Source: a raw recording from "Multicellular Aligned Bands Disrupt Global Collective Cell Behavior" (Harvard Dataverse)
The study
The authors confine primary pig aortic valve interstitial cells to circular collagen islands, nominally 400 µm across, printed on soft polyacrylamide gels (about 20 kPa), and study how the cells behave as a group over days in culture.

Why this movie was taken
It is one of a set of islands imaged daily with calcium depleted by 1 mM EDTA, added 24 or 48 h after seeding; this is a 48 h island. EDTA is inferred to go in just after frame 2 and stays to the end. The group comes from the authors' slides, the dose from the paper; the cell type is inferred. Grey is 20x phase contrast, with no fluorescent marker; 0.70 µm per pixel, field 694 µm. There are four frames about a day apart, culture days 1 to 4 (0, 23.9, 47.1 and 70.8 h; day 1 is about 24 h after seeding). Single cells cannot be followed between frames. Focus, contrast and position vary between visits; frames are binned, background-evened and not registered. No untreated island is shown alongside.

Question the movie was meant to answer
How do the cells' arrangement and their cover of the island compare before and after calcium depletion?

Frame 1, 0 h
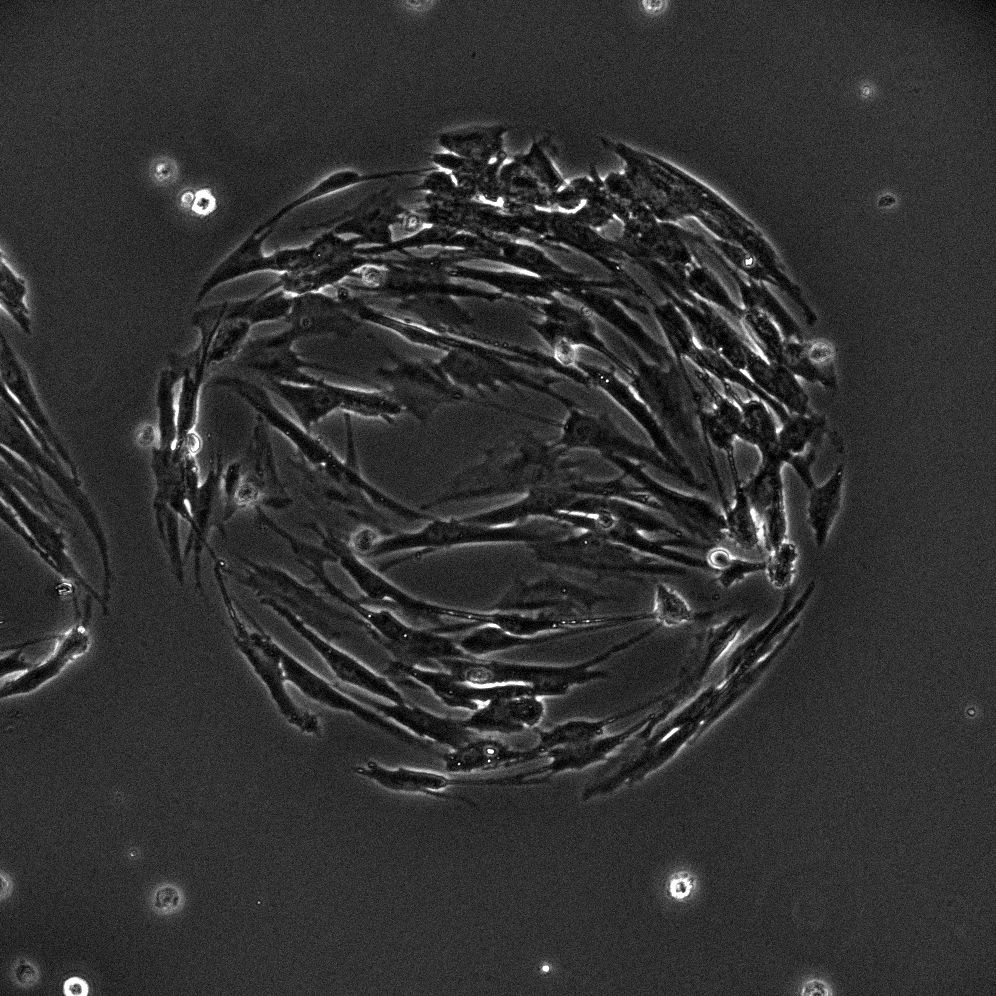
Valve interstitial cells, the contractile fibroblasts that maintain the valve's matrix, hold this collagen island through integrins and pull on the soft gel with actomyosin. The bare polyacrylamide around it offers almost no adhesion, so the printed edge sets the group's boundary. In such cells, cadherins that need extracellular calcium link neighbours and can pass tension from cell to cell. EDTA, due after the next frame, should weaken those links, but it also binds magnesium, which integrins use, so it could loosen grip on the collagen too. Phase contrast shows shape and cover, not junctions or force.

About a day after seeding and still untreated, the cells have spread into long spindles but have not closed the layer. Rim cells bend along the boundary, probably because a long cell there can only extend along the edge, while many interior cells run across the island in loose, locally parallel streams. Cover is uneven: cells crowd and overlap along the upper and right-hand rim, while open collagen remains in the interior, crossed by thin processes and a few flat, faint cells. Rounded cells on the surrounding gel have not spread, as expected without ligand; some may be dead. This is the pre-depletion baseline.

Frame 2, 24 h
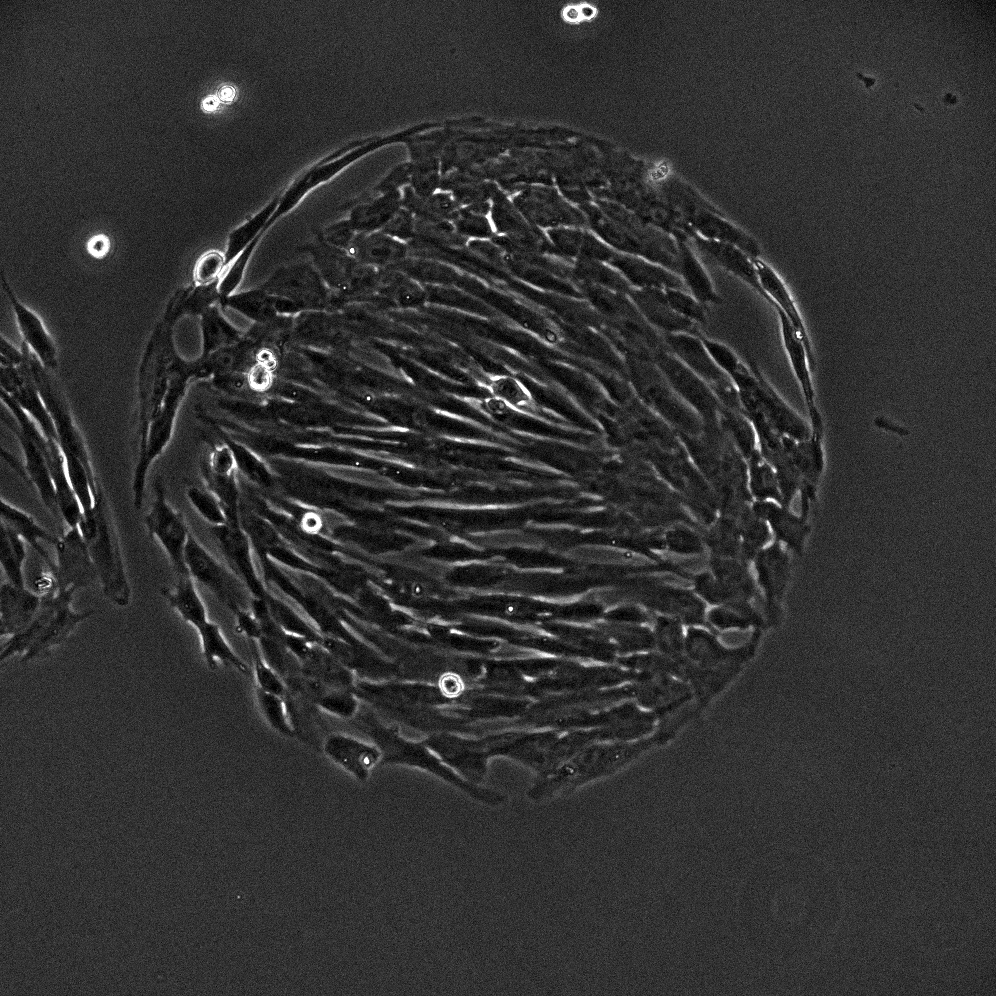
Still without EDTA, the valve cells have nearly closed the layer: the open collagen that broke up the interior a day ago, about a quarter of it, is now packed with spindles. Division, further spreading and migration inward from the crowded rim could all contribute, and daily frames cannot separate them. As they filled in, the interior cells merged their loose streams into one band running across the island, tilted about 18° from horizontal as the streams already were, probably because crowded spindles align with their neighbours. Toward the top, cells are shorter and more polygonal, so order is not uniform.

Gaps now lie mainly near the boundary. Slender cords of rim cells arch over bare patches of roughly 3,000 to 4,000 µm² at the upper left and upper right, and the rim is still loose or open at the left, lower left and bottom. The upper-left patch is not new: a single spindle already bowed over a smaller one there a day ago. The upper-right patch was crowded before, so cells there have moved or pulled away. The smooth, curved margins suggest contractile tension carried between cells and their anchor points, though force is not measured. This well-covered, aligned layer is the reference for calcium depletion.

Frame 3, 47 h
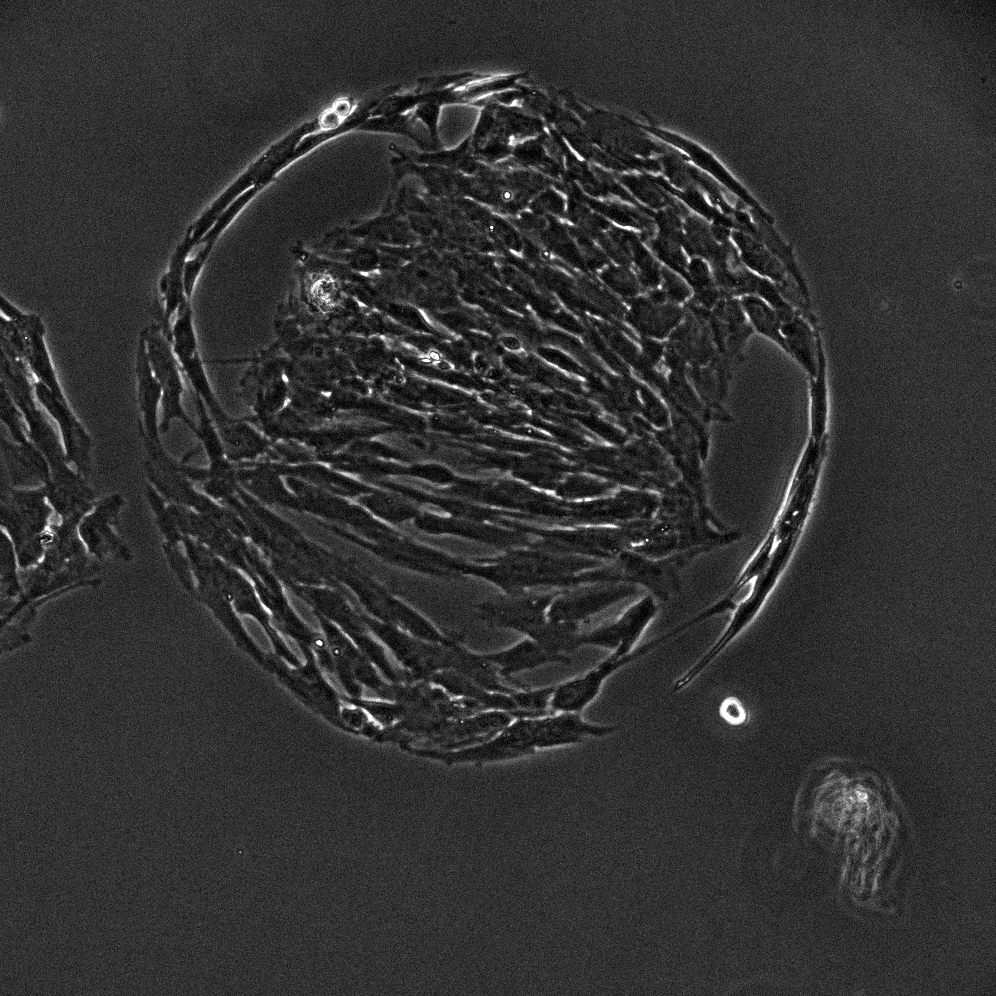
After about a day in EDTA, the valve cells have pulled apart in places as a layer but kept their hold on the island. The interior sheet has drawn away from the rim: the upper-left gap has roughly tripled to about 12,000 µm² and spread down the left flank. On the right, cells have covered most of the earlier upper-right gap, while a larger one has opened lower along the same flank and runs into a new bare sector where the rim is broken at the lower right. Slits separate spindles in the lower interior. Cells still look spread, so wholesale integrin release is unlikely; removing divalent cations alone also left fibroblast focal adhesions on type I collagen intact [PMC4094514]. Weakened cadherin links giving way under the cells' own contraction would fit: in confined rat fibroblasts, another calcium chelator, EGTA, reduced cell-cell adhesion without lowering traction [PMC8478414].

Loss of contact is incomplete. Cells still form long, slender rim cords with smooth inner margins, while the facing sheet edge is ragged and a thin strand spans the left gap. If the medium holds the usual ~1.8 mM calcium, 1 mM EDTA would leave some free calcium, and perhaps working junctions. Interior spindles keep nearly the same direction, though less uniformly in the upper half, and cells have closed the loose lower-left rim, so they still move or spread.

Because the upper-left gap predated EDTA and no untreated island is shown, continued contraction alone could explain part of this.

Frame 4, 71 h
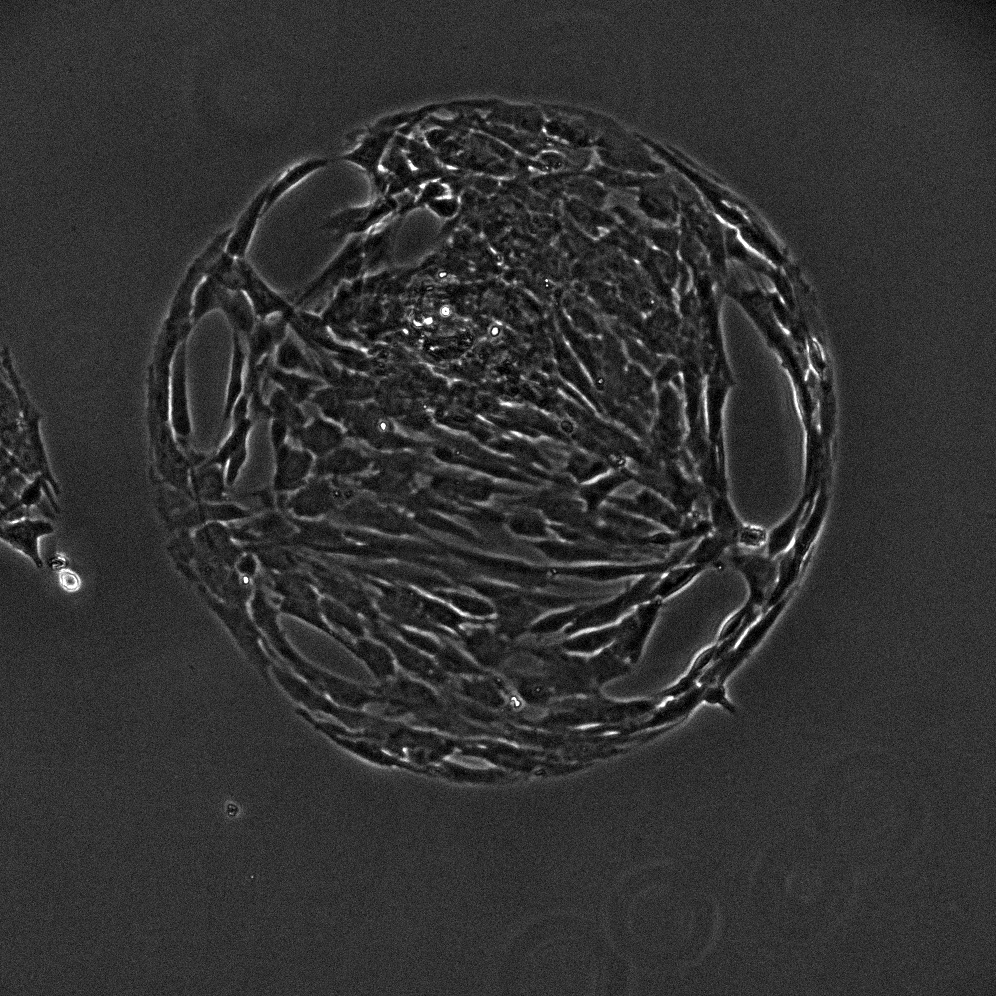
Still in EDTA after about two days, the valve cells have partly rebuilt the layer rather than coming further apart. The rim, broken at the lower right a day ago, is a continuous ring again, thinned to a single slender link at the upper left; the bare sector it has enclosed remains as a hole of about 4,000 µm². Multicellular bridges now divide the large upper-left gap into smaller holes, and the slits in the lower interior have mostly closed. The right-hand gap persists, somewhat smaller, but long cells line its formerly ragged inner edge, leaving a smooth curve that suggests tension carried along connected cells. Migration, spreading and division could all have supplied the cover.

This recovery in the continued presence of EDTA argues against a complete and lasting loss of cadherin contact: contacts may have persisted or re-formed with residual calcium, or contraction may have opened the gaps largely independently of EDTA.

Spindles still run side to side through the lower interior, while the upper interior is now more polygonal and much less aligned. That need not be a calcium effect: rat fibroblasts confined to circles also become more compact between 24 and 48 h without depletion [PMC8478414]. Compared with the pre-EDTA layer, the interior is as well covered, but large holes near the rim take up about 11% of the island instead of about 4%, and order is patchier; adhesion to the island persists. Without an untreated island, calcium's share cannot be isolated.

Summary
Valve interstitial cells grip a collagen island through integrins, pull on the soft gel with actomyosin, and probably share tension through calcium-dependent cadherin contacts. Bare gel outside the print confines them. At 0 h, untreated spindles curved along the rim and ran in loose streams across a patchy interior. By 24 h, still untreated, they had nearly closed the layer and aligned into one band across the island, although rim cords arched over gaps at the upper left, where a smaller gap already existed, and upper right. At 47 h, about a day into EDTA, the sheet had drawn away from much of the rim: the upper-left gap had tripled, a new gap had opened low on the right flank while the earlier upper-right one was mostly covered, and the lower-right rim was broken. By 71 h, cells had restored a continuous rim and bridged the upper-left gap, leaving several holes, while the upper interior lost alignment. Cells stayed spread on the island throughout, so EDTA did not cause wholesale loss of adhesion. Contraction, probably opposed by migration, spreading or division, fits this sequence; neither force nor junctions were seen.

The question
The movie answers this partly. Before depletion, cells went from patchy cover, with roughly a quarter of the island bare (0 h), to a nearly closed, aligned layer with a few peripheral gaps, at most about a tenth bare (24 h). After depletion, the bare share rose to about 18% at 47 h and fell back to about 10% by 71 h, when the interior was closed again but large rim holes still covered more of the island than at 24 h. The band's direction hardly changed; it persisted in the lower interior, while alignment in the upper interior weakened at 47 h and was mostly lost by 71 h. The 24 and 47 h frames show the change best.

Its cause stays open: one gap predated EDTA, recovery occurred in its presence, and no untreated island is shown. Sister islands also argue against a simple EDTA effect. Three others treated from 48 h ended better covered than before EDTA; one of them opened a similar notch and bridged hole at its edge after a day and closed it by the next. Two islands treated from 24 h also kept or gained cover in the first day, but after about three days in EDTA were reduced to largely separate spindles. Longer or earlier depletion may therefore matter more, though exposure and starting density differ.

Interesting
1. The largest gaps open at the upper left and along the right flank (24 to 71 h), broadly where the interior band meets the rim at a steep angle, though some lie off its ends. Misaligned neighbours may adhere or share load poorly there. Low confidence: sister islands with clear bands mostly lack such gaps. Test: map orientation and gap positions over many islands, with traction force microscopy.

2. The sheet edge facing the right-hand gap was ragged at 47 h and smooth, lined by long cells, at 71 h. Cells may have rebuilt a tension-bearing cable despite EDTA. Sure of the shape change, unsure of the mechanism. Test: stain cadherin and actin, measure free calcium, cut the edge with a laser and measure recoil, and block myosin.

3. Polygonal cells sit beside spindles, and the upper interior becomes crowded and granular by 71 h. This could reflect lower tension, layering, cell death, a mixed population, or the compaction seen in other confined fibroblasts [PMC8478414]. Low confidence, since focus affects texture. Test: confocal stacks with α-smooth muscle actin, endothelial and death markers.

